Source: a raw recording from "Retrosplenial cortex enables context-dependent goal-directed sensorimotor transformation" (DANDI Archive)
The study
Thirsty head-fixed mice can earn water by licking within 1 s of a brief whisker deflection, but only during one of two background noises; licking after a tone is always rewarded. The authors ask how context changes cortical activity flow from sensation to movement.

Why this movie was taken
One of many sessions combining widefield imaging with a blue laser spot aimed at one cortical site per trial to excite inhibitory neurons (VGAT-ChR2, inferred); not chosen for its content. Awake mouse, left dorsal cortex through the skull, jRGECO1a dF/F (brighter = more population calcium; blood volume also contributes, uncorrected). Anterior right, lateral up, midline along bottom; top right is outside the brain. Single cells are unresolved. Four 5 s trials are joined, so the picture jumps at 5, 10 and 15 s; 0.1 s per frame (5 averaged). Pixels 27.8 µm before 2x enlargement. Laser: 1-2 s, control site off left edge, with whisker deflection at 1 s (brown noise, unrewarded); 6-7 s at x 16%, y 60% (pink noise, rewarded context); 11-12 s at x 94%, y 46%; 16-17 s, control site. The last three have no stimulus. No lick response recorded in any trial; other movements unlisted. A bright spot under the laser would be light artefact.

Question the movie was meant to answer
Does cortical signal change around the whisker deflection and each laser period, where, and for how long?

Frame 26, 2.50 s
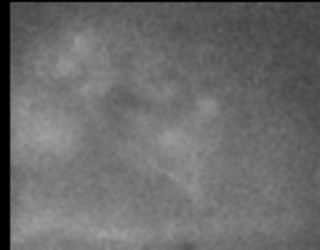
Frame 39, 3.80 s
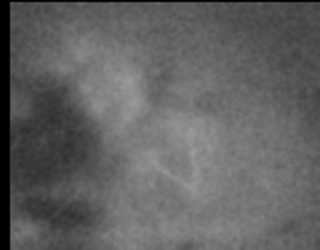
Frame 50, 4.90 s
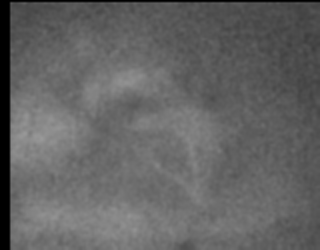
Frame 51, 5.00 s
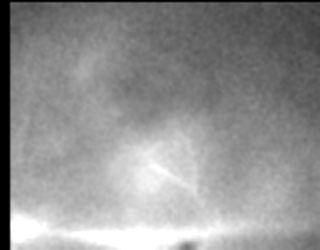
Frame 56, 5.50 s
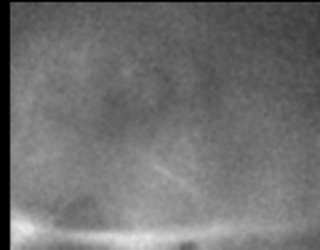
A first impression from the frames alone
Visual and retrosplenial cortex dip again 1.5-2.5 s after control light ends, in a similar paired shape. Seen: with no light or listed stimulus, visual cortex drops sharply at 3.80-4.00 and 4.30-4.50 s, and again at 18.50 s, about 1.8 and 1.5 s after light-off. At 3.80, 16.40 and 18.50 s a visual trough and a separate posterior retrosplenial trough appear together with a less affected strip between, so light-driven and later dips share part of their layout. Inference: a delayed after-oscillation of a visual-retrosplenial network could follow strong inhibition; established work describes shared slow bouts in these areas. A spontaneous down-state or movement is equally possible from two trials.

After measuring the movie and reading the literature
Visual and retrosplenial cortex dip together between stimuli
In an awake mouse, visual cortex and nearby retrosplenial cortex briefly went dark together about two seconds after a control light ended, but similar dips followed light at other sites and a few occurred in a recording without laser, so they need not be an echo of the light.

Tests that could not be run come first: there is no movement or blink scoring, no 50 Hz data, and no laser-free trial within the laser movies. So the cause of these dips, and any general laser effect, stay untested.

What is seen: in the first trial, visual cortex recovers within half a second of light-off, then falls by about 3.6% at 4.0 s and again by about 3.5-3.9% at 4.4 s, recovering by 4.8 s. Posterior retrosplenial cortex falls too, with a strip between falling about half as far as V1 at 3.8 and 4.3 s; the separation is weak at 4.0 s. Image jitter is 0.4 px or less and V1 is not clipped then. Five-frame averaging would blur, not create, such dips, and the joins are elsewhere. It does prevent proof of a rhythm.

The fourth-trial repeat is weaker: about 1.5% at 18.5 s, one frame, then a broad fall that includes motor and auditory cortex. The light-driven maps lack a separate retrosplenial lobe once baseline is removed.

The delayed after-oscillation is not supported across movies. V1 dips over 1.5% at 1-3 s after light occur in 4 of 7 control-site and 6 of 9 other-site trials. In control trials 8 of 15 dips fall in that window, with 7.7 expected from its length. Focal paired dips occur there in 4 of 7 and 5 of 9 trials. The same mouse without laser shows three modest focal paired events in 30 s; the calcium-insensitive movie shows none.

Some measurements go the other way. In this movie alone, both control trials and neither other-site trial have such a V1 dip. The no-laser clip has a lower dip rate, 0.13 against 0.75 per second at matched sampling, and only one dip deeper than 2%; it is a different session. Its largest V1 trough, which I first took for a paired event, is not: retrosplenial cortex was already dark and did not fall further. With seven control trials in two mice a moderate laser effect is not excluded.

I therefore favour spontaneous shared suppressions, at about 70%, in these two calcium mice only. The nearest work opened, PMC12894671, already reports spontaneous and visually evoked 5 Hz bouts in V1 and retrosplenial cortex of awake mice, with hyperpolarising phases and without barrel or motor involvement. Known rebound after photoinhibition is excitation decaying over hundreds of milliseconds. The source passages and captions read do not report late dips. What is left as new is only another probable instance, in calcium.

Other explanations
(1) Delayed after-oscillation after strong inhibition: about 10%. For: 2 of 2 control trials against 0 of 2 others in this movie, and the low no-laser rate. Against: no excess in 7 control against 9 other-site trials; times differ (1.8-2.4 s vs 1.5 s); V1 is back to baseline 0.5 s after light in trial 1. A general effect of laser at any site is not excluded, because the laser movies contain no laser-free trials.
(2) Bout triggered by seeing the blue flash: about 8%. For: evoked V1/retrosplenial 5 Hz bouts are published; it could act after any laser site. Against: late onset, variable timing. Untested.
(3) Movement, blink or arousal change as main driver: about 10%, overlaps the leading explanation. Untestable here, no video scoring.
(4) Blood, image motion, camera, averaging or splicing: about 2%. Against: recovery in 0.1-0.2 s, focal form, jitter 0.4 px or less, 0 of 1 tdTomato movie; events lie 1.2 s or more from joins at 3.8 s and 0.5 s or more at 4.4 s.

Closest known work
PMC12894671 (opened in passages), nearest: widefield voltage imaging in awake mice; 5 Hz bouts with hyperpolarising phases in V1, spontaneous (median 540 ms, 0.025/s) or visually evoked, accompanied by retrosplenial but not barrel or motor cortex. Same: area pair, sub-second repeated troughs, anterior areas mostly spared in trial 1. Differs: calcium, laser task, 10 frames/s cannot show 5 Hz. Left as new: only an instance in this dataset.
PMC6892606 (opened in passages): rebound after photoinhibition is excitation decaying over hundreds of ms.
PMC12369306 (opened, abstract-level passages): rebound in anaesthetised V1, excess spiking.
Not opened, search abstracts only: PMC9376099 (3-6 Hz visual feedback waves); PMC11543908, PMC4686123 (optogenetic light activating the visual system).

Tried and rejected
Image motion. Clipping (not in V1 at 3.8-4.4 s). Excess after control light: not found across movies, though present in this movie alone (2 of 2 vs 0 of 2). My own earlier use of the no-laser 15.6-15.9 s frames as a paired dip: withdrawn. 5 Hz rhythm: retrosplenial troughs at 3.8, 4.0, 4.3 s, too few and too coarsely sampled. Lag: best at zero (0.81; 0.72 with retrosplenial 0.1 s earlier), unresolved. Some template hits in 103 accompany broad rather than focal darkening, hence the stricter focal test in a check.

